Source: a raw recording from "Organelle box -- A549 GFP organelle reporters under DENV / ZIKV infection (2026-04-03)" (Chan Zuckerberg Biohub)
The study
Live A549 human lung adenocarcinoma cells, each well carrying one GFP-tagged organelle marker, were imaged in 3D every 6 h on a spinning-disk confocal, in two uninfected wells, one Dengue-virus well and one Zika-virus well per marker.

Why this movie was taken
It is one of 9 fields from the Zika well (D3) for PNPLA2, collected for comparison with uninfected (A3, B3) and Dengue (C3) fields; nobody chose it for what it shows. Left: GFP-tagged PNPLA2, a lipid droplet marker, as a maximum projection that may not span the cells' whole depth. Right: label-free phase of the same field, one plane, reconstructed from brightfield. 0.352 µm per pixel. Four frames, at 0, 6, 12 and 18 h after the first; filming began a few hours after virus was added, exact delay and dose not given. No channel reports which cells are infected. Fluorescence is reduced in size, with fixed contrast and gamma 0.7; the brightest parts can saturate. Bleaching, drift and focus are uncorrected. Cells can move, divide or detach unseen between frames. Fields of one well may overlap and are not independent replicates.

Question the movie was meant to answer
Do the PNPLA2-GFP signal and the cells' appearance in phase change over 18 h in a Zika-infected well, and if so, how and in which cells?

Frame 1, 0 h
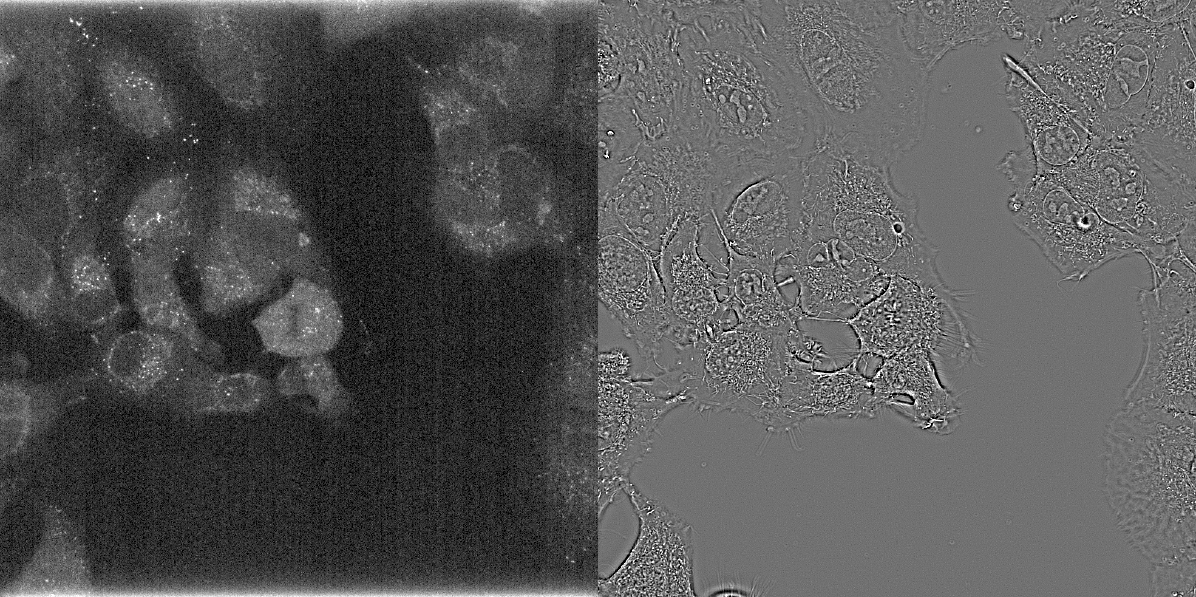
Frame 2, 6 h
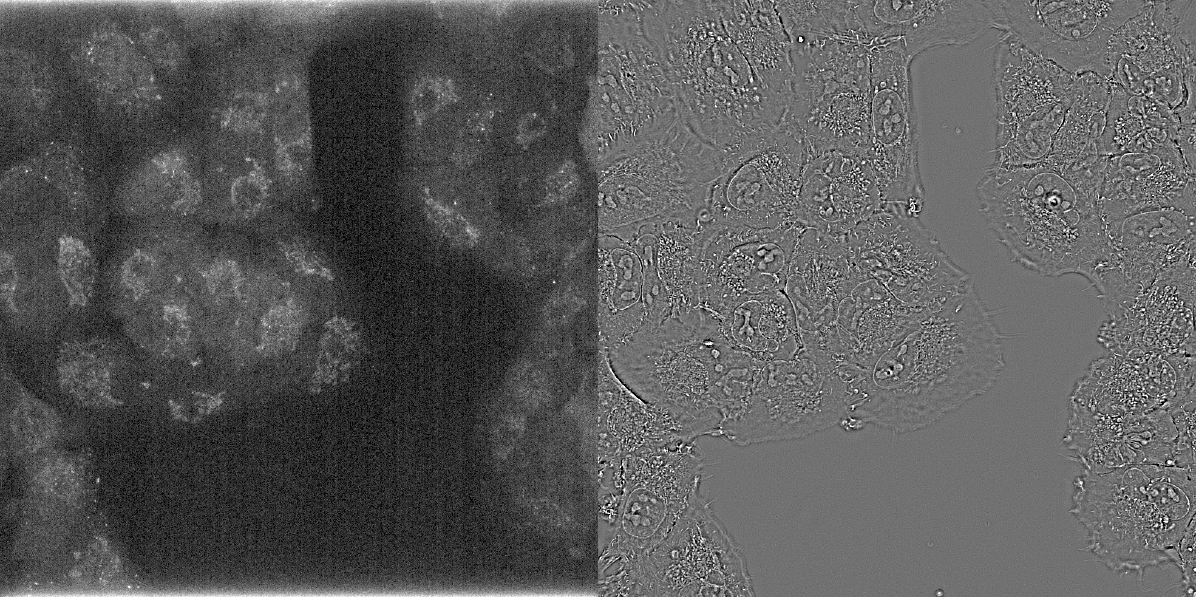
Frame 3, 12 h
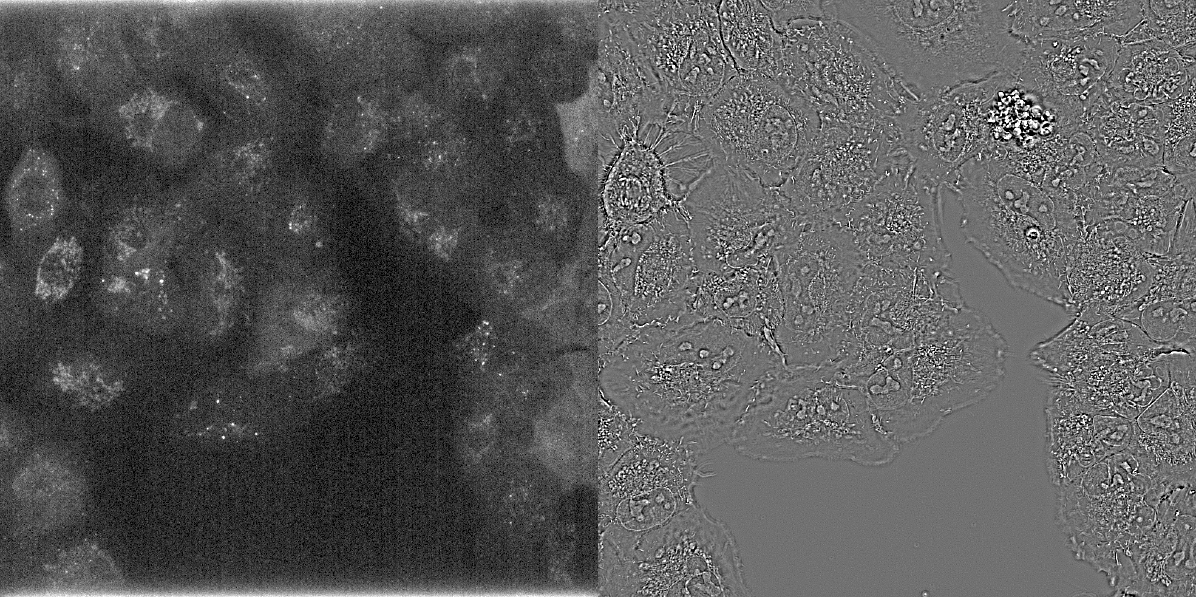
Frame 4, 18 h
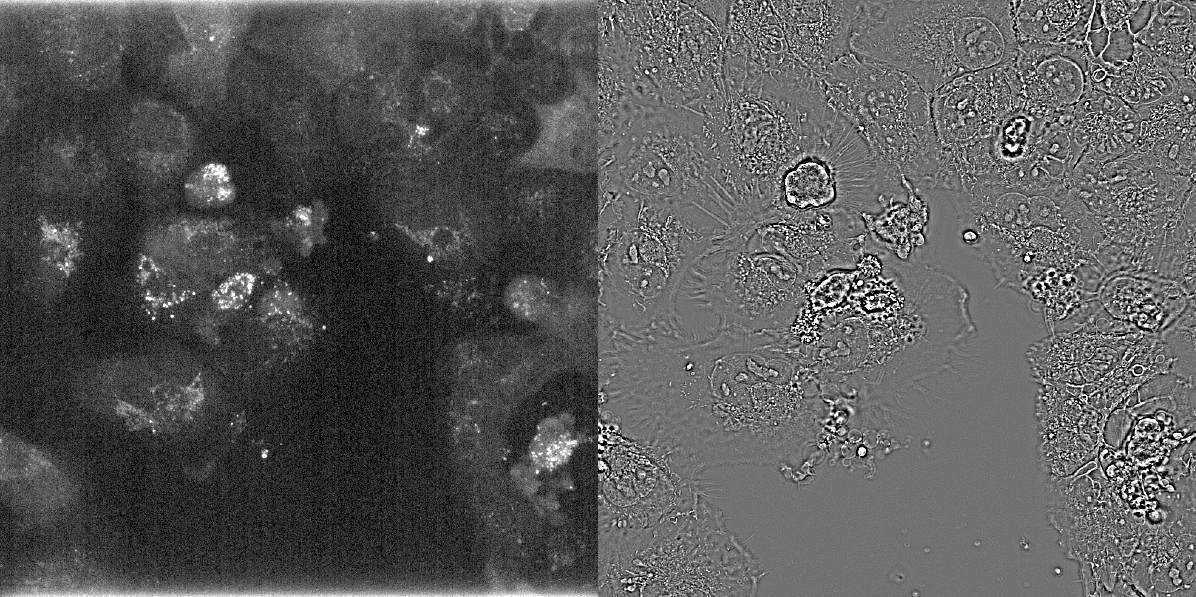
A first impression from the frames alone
A still-spread cell gathers PNPLA2 into bright beads while its neighbours fail. At 12 h one spread cell has a few bright clumps beside its nucleus. At 18 h a probably identical, still-spread cell has a crescent of much brighter beads, and my earlier comparison found similar total signal. This argues for redistribution of existing lipase rather than new expression or simple thickening. PNPLA2 recruitment to growing droplets is established biology, so lipid loading under stress is plausible. If beading comes before contraction it would be a pre-damage state. Identity across 6 h is inferred, and lysosomes or aggregates remain possible.

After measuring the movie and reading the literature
A still-flat cell beads its fat-cutting enzyme
In one field of a Zika-exposed well, one cell that is still flat gathers about a quarter of its fat-droplet enzyme signal into bright beads while cells beside it round up and die, but its infection, its later fate and the nature of the beads are all unknown.

Not testable here: whether the beads are lipid, whether the cell is infected, and whether it later dies. What follows concerns one cell.

PNPLA2 (ATGL) is the lipase that starts fat release from lipid droplets, and GFP-ATGL is known to sit on them (PMC3669214). At 12 h a flat cell has a few clumps and dots by its nucleus; at 18 h a flat cell in nearly the same place, still touching a similar partner, carries a bright crescent of beads. Its phase texture is that of an attached cell, not of the contracted one beside it (RMS 46 against 84). Bead share rises from 0.09 to 0.26, at 9 of 9 settings. The touching cell stays at 0.03, which argues against focus or gain. Two other attached cells rise to 0.14 and 0.08, so the change is graded.

In a blind scan only 2 of 427 low-contrast windows exceed 0.2, both around this cell; at 18 h, 0 of 24 uninfected and 0 of 8 Dengue windows exceed even 0.1. An earlier scan missed this cell and its negatives are not used.

The mechanism is less secure. Equal-area totals are similar, and the median hardly moves, so large new expression or thickening is unlikely. But between 12 and 18 h the total rises about 10% and the non-bead pool falls only 6%; a maximum projection cannot give protein amounts. Beads coincide with dense granules, as ordinary puncta do, which fits droplets without excluding lysosomes. Uptake of neighbours' debris is also open; the beads are only slightly farther from it than the cell as a whole.

Evidence against a virus effect: the two other Zika fields do not end above where they began, and none of the 5 other movies has such a late flat cell. Beaded cells also occur without virus at 0 h, though the clearest are partly drawn in.

Evidence against a general pre-damage stage: cells at 12 h nearest the later contracted one had bead shares of 0.01-0.06, so if they are its precursors they were not strongly beaded. A six-hour gap allows either order. The target is beaded and uncontracted at 18 h, and filming ends.

No paper accompanies the record. Published Zika work reports fewer droplets in hepatoma cells and more in neural cells with less ATGL; droplets are also associated with apoptosis. A stressed cell loading droplets is the simplest reading, a new case of a known kind. Imaging every 10-20 min with lipid and lysosome dyes, then viral antigen, would decide it.

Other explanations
1. Lysosomes, lipophagic vesicles or aggregates (about 25%). For: perinuclear clumps; ATGL also promotes lipophagy (review). Against: nothing decisive; dense granules fit droplets but lysosomes can be dense. Not excluded.

2. Material taken up from, or overlying from, failing neighbours (about 15%). For: dying cells lie close, nearest bead 15 px. Against: clumps at 12 h before the adjoining cells failed; 14 of 18 beads lie at x below 175, the left part of the cell. The distance test is weak: median bead distance to failing material 44 px against 39 px for the whole box. Not excluded.

3. Thickening, focus, gain, bleaching or maximum projection (about 5%). Flat phase, near-constant median, flat touching cell and stable background argue against. A maximum projection could brighten beads newly brought into its depth, and its sum is not protein amount.

4. Ordinary beading without virus. Shown in uninfected cells at 0 h, up to 0.18, but the clearest have bright outlines or retraction edges, so are partly drawn in, not flat. By 18 h 0 of 24 uninfected windows exceed 0.1.

5. A different cell at 18 h (about 25%, compatible with 1-4). The 18 h state would stand and the time course would not.

6. New expression: no clear total increase, but turnover and the projection prevent exclusion.

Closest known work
Nearest opened: PMC3669214: GFP-ATGL sits on LipidTOX-stained droplets in oleate-fed HeLa cells. Same reporter behaviour; no virus, death or time course.

PMC7381349 (opened): Zika lowers droplet number in Huh-7 at 24 h, fixed cells; opposite direction.

PMC9667116 (opened): Zika gives fewer, smaller droplets and lipophagy in Huh7, with no significant change in ATGL protein; passages read show no ATGL localisation over time.

PMC9992922 (opened): Zika raises droplets and lowers ATGL in neural cells; passages read show no live ATGL.

PMC4722626 (opened): states droplet formation is associated with apoptosis and shows more droplets with lower survival in renal cancer cells; suggests droplets may be downstream of apoptotic/mitochondrial changes.

PMC9604050 (opened): review of droplets in Zika infection.

PMC7316345 (abstract only) and PMC13737787 (abstract only): ATGL in other Flaviviridae.

Left as new: one flat A549 cell with rising live PNPLA2-GFP beads beside failing cells.

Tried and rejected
- Focus, gain, exposure: rejected by the flat touching cell and stable background.
- Thickening: unlikely from unchanged median and phase.
- 'Constant total proves redistribution': not upheld.
- Well-wide Zika effect: not seen in 2 of 2 other Zika fields.
- Beads lie away from the debris: only weakly so (44 against 39 px).
- Precursors of failed cells: low bead share at 12 h, against a general pre-damage state.
- First cell-count attempt, circles on phase-texture peaks: it missed the target (maximum 0.133 among 6 attached peaks at 18 h), so its negatives were not used. The dense scan recovers the target at 0.312.
- Scan without shape filter: high windows included debris and a bright cell's edge; crops inspected.
- Positive check: contracted 0.328 and rounded 0.197 recovered.

